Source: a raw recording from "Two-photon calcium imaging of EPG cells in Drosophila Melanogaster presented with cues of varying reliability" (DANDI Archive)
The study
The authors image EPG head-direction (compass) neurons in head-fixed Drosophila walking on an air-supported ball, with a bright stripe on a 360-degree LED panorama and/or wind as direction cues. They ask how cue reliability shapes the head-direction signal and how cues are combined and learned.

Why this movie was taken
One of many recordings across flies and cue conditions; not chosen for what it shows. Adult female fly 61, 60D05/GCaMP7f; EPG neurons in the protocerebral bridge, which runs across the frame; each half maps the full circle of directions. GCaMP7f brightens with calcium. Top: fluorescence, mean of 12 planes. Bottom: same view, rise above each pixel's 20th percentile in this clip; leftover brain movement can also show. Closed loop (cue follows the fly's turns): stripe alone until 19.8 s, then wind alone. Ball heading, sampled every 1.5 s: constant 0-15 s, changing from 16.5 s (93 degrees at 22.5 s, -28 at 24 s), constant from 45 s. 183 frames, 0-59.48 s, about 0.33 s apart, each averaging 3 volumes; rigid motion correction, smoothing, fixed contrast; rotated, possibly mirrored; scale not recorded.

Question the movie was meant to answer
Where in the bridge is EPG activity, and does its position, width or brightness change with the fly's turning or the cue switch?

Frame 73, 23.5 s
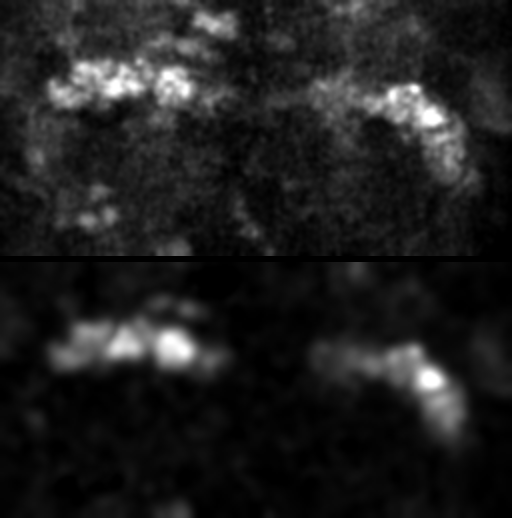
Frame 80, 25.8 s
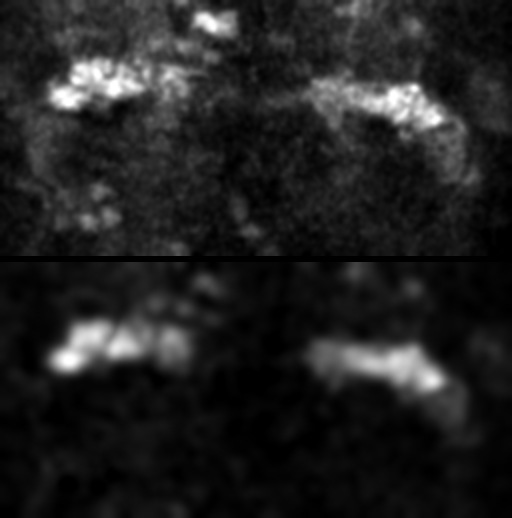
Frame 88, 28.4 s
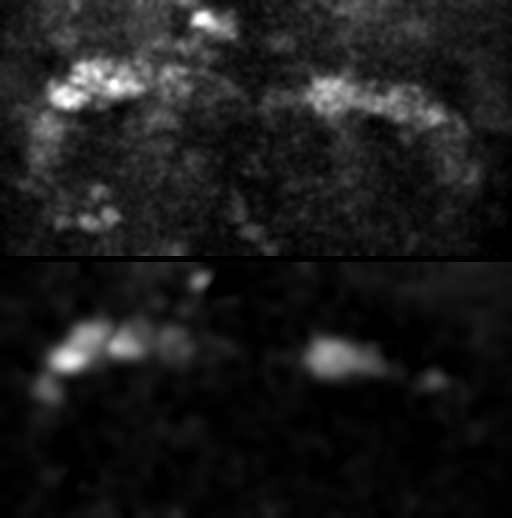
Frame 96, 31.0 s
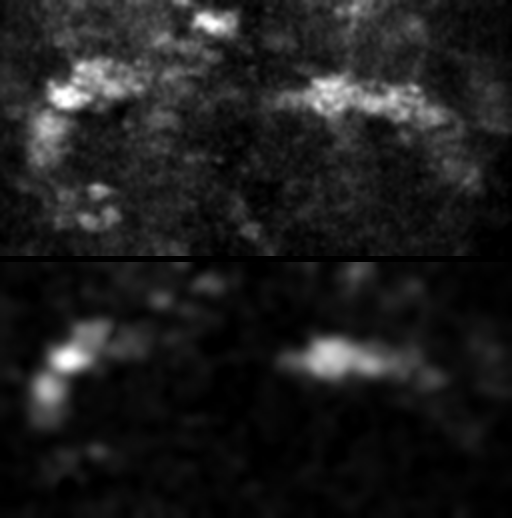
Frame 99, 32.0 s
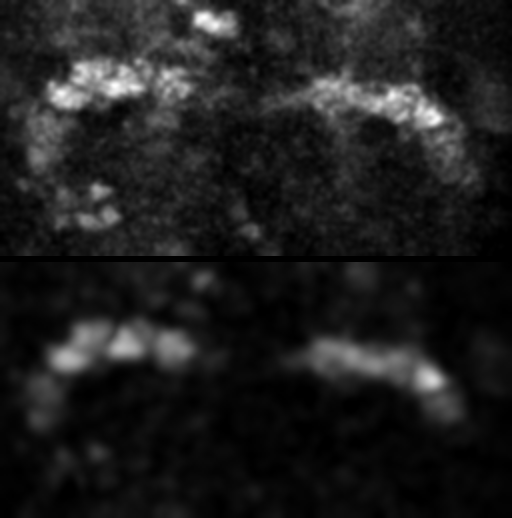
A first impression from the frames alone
The compass-to-ball offset moves by about three glomeruli after stripe loss, then appears to settle. Seen in the frames: the bump ends about three glomeruli from its opening place, although the ball is only 12 degrees from its opening heading. The offset changes mostly between about 22.5 and 34 s. Afterwards similar headings recall similar places: 44 degrees near 36.6 s and 33 degrees near 42.2 s both put the bump at its far position, and a return toward 2 degrees at 37.3 s pulls it back less than a glomerulus. Inference: pure accumulation of integration error need not stop. An offset that shifts over about 10 s and then holds looks more like re-anchoring to wind under a different map alignment. The alternative is that the fly simply turned less after 34 s, so fewer errors accumulated.

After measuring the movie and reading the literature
Fly compass shifts, then holds, after cue swap
In one fly whose guiding stripe was replaced by wind, the internal compass signal moved about 130-170 degrees relative to the fly's own turning, mostly within about 12 seconds, and then stayed roughly put; whether it lined itself up with the wind or simply lost its bearings and then stopped because the fly turned less is untested.

What is missing comes first: continuous ball data, later wind blocks of this fly, and darkness or unswitched controls were not available, so the cause of the shift is untested. The claim concerns one switch in one fly.

What is seen. EPG neurons hold a bump of activity that should turn with the fly; bump plus ball heading gives the offset. Both bridge halves agree on bump position (r 0.98-0.99). Between start and end the offset changes by about 130 to 170 degrees depending on normalisation, roughly three to four glomeruli. About -130 degrees comes at 22.5-34.5 s and -4 to -12 at 34.5-45 s, although the fly still turned 105 degrees. In that window bump and ball correlate again (r about -0.9, n=8, at lags 0-0.3 s). Brain movement is too small to explain this and cell bodies brighten with the new position. Averaging planes and volumes could widen the bump but not move its resting place.

What speaks against a clean story. At 16.5-19.5 s, stripe still on, the first turn already shifted the offset by 43-49 degrees, mostly reversed by 22.5 s. The hold is loose: the bump wanders more while the fly stands in wind (SD 9-18 degrees) than it did under the stripe (5-11), and the normalised offset still moves about 17 degrees. The fly stood still from 45 s, when an attractor would hold anyway. My earlier idea of hopping between two places failed its test (0 of 34 frames), and the extra breadth at 23-34 s shrinks when the floor is removed.

Interpretation. Re-anchoring to wind is my best reading at 0.45, unanchored integration error close behind at 0.4. For anchoring, offset variance per degree turned falls 2.6 to 9-fold after 34.5 s. Against it, the breakpoint was chosen afterwards (scan p 0.002 to 0.11 depending on lag), the direction of the shift is no stronger than random signs (p 0.21-0.36), and ratios around 2 to 3 also appear in other flies, including one that does not hold.

Other flies. A clear step and hold appears in 1 of 5, after the reverse switch (+56 degrees). Of the two other stripe-to-wind flies, one is doubtful and one not decodable; the remaining two do not hold.

Known work. The source paper (PMC12321575) measures separate offsets for stripe and wind, up to almost 180 degrees apart, and says offsets take about 30 s to stabilise after a cue shift. Mouse head-direction cells drift without landmarks and reset when one returns (PMC10060160). Only the time course of this single switch is left as new.

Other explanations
(a) Path-integration error with no anchor, ending because the fly turned less and then stopped: 0.4. For: step signs compatible with random, the still period, no recurrence in the other stripe-to-wind flies; the source reports drift with the airflow off. Against: error per degree turned also fell, on only 7-8 samples, lag-dependent.
(b) Over-unity or direction-dependent gain of bump to ball, possibly created by 1.5 s heading samples that miss fast turns: 0.12 as main cause, likely contributor. For: slope -3.1 to -3.4 at 26-34.5 s at lags 0-0.3 s (n=6), but only -0.6 to -1.2 at lags -0.6 to -0.3 s; 100 deg of bump for 44 deg of ball before the switch. Against: the net change remains with the fly still at +12 deg, so aliasing alone cannot make it.
(c) Motion, bleaching, projection, averaging or decoding artefact as cause of the net shift: 0.03. Against: checks. Averaging 12 planes and 3 volumes (0.33 s) can blur a moving bump and inflate its width, but cannot move its resting place between the still periods 0-15 and 45-59 s. In 23-34 s the vector strength is equal in slow and fast frames (0.35 and 0.35; rho -0.23, p 0.19), so blur is not the main cause of breadth. The 60 s excerpt does limit the claim that the offset settles.

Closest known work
Nearest, opened: PMC12321575 (source). Same protocol; cue-specific offsets up to nearly 180 deg apart; about 30 s to stabilise after a cue shift. It averages offsets per block and discusses shifts of a cue during two-cue blocks. Left as new: only the time course of one stripe-to-wind switch in one fly. PMC10060160 Ajabi 2023 (opened, passages): mouse head-direction offset drifts in darkness, then resets at varied speeds when a landmark reappears; different species, visual cue only. PMC7507644 Okubo 2020 and PMC4704792 Seelig and Jayaraman 2015: tried, not in the open collection. PMC7753972 Fisher 2019 and PMC8115876 Kim 2019: cited by the source, not opened.

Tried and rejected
Hopping between an old and a new place, offered in my first draft: tested and dropped. Of 34 frames at 23.3-34.4 s, a mixture of old and new profiles beats the best single profile by more than 0.1 R2 in 0; a single intermediate profile beats the mixture in 17; positions spread evenly over 30-deg bins (5, 7, 7, 4, 5, 5, 1). All offset change after stripe loss: rejected, 43-49 deg appears at 16.5-19.5 s and mostly reverses. Smooth drift: rejected, steps alternate; bump speed 69 deg/s at 22.5-34.5 s against 21-26 after. Blur by averaging as the cause of breadth: not supported. Decoder choice, halves, centroids and four periods change the size of the shift, not its presence. Common signature across flies: not found. rec_15982029 dropped, not decodable.

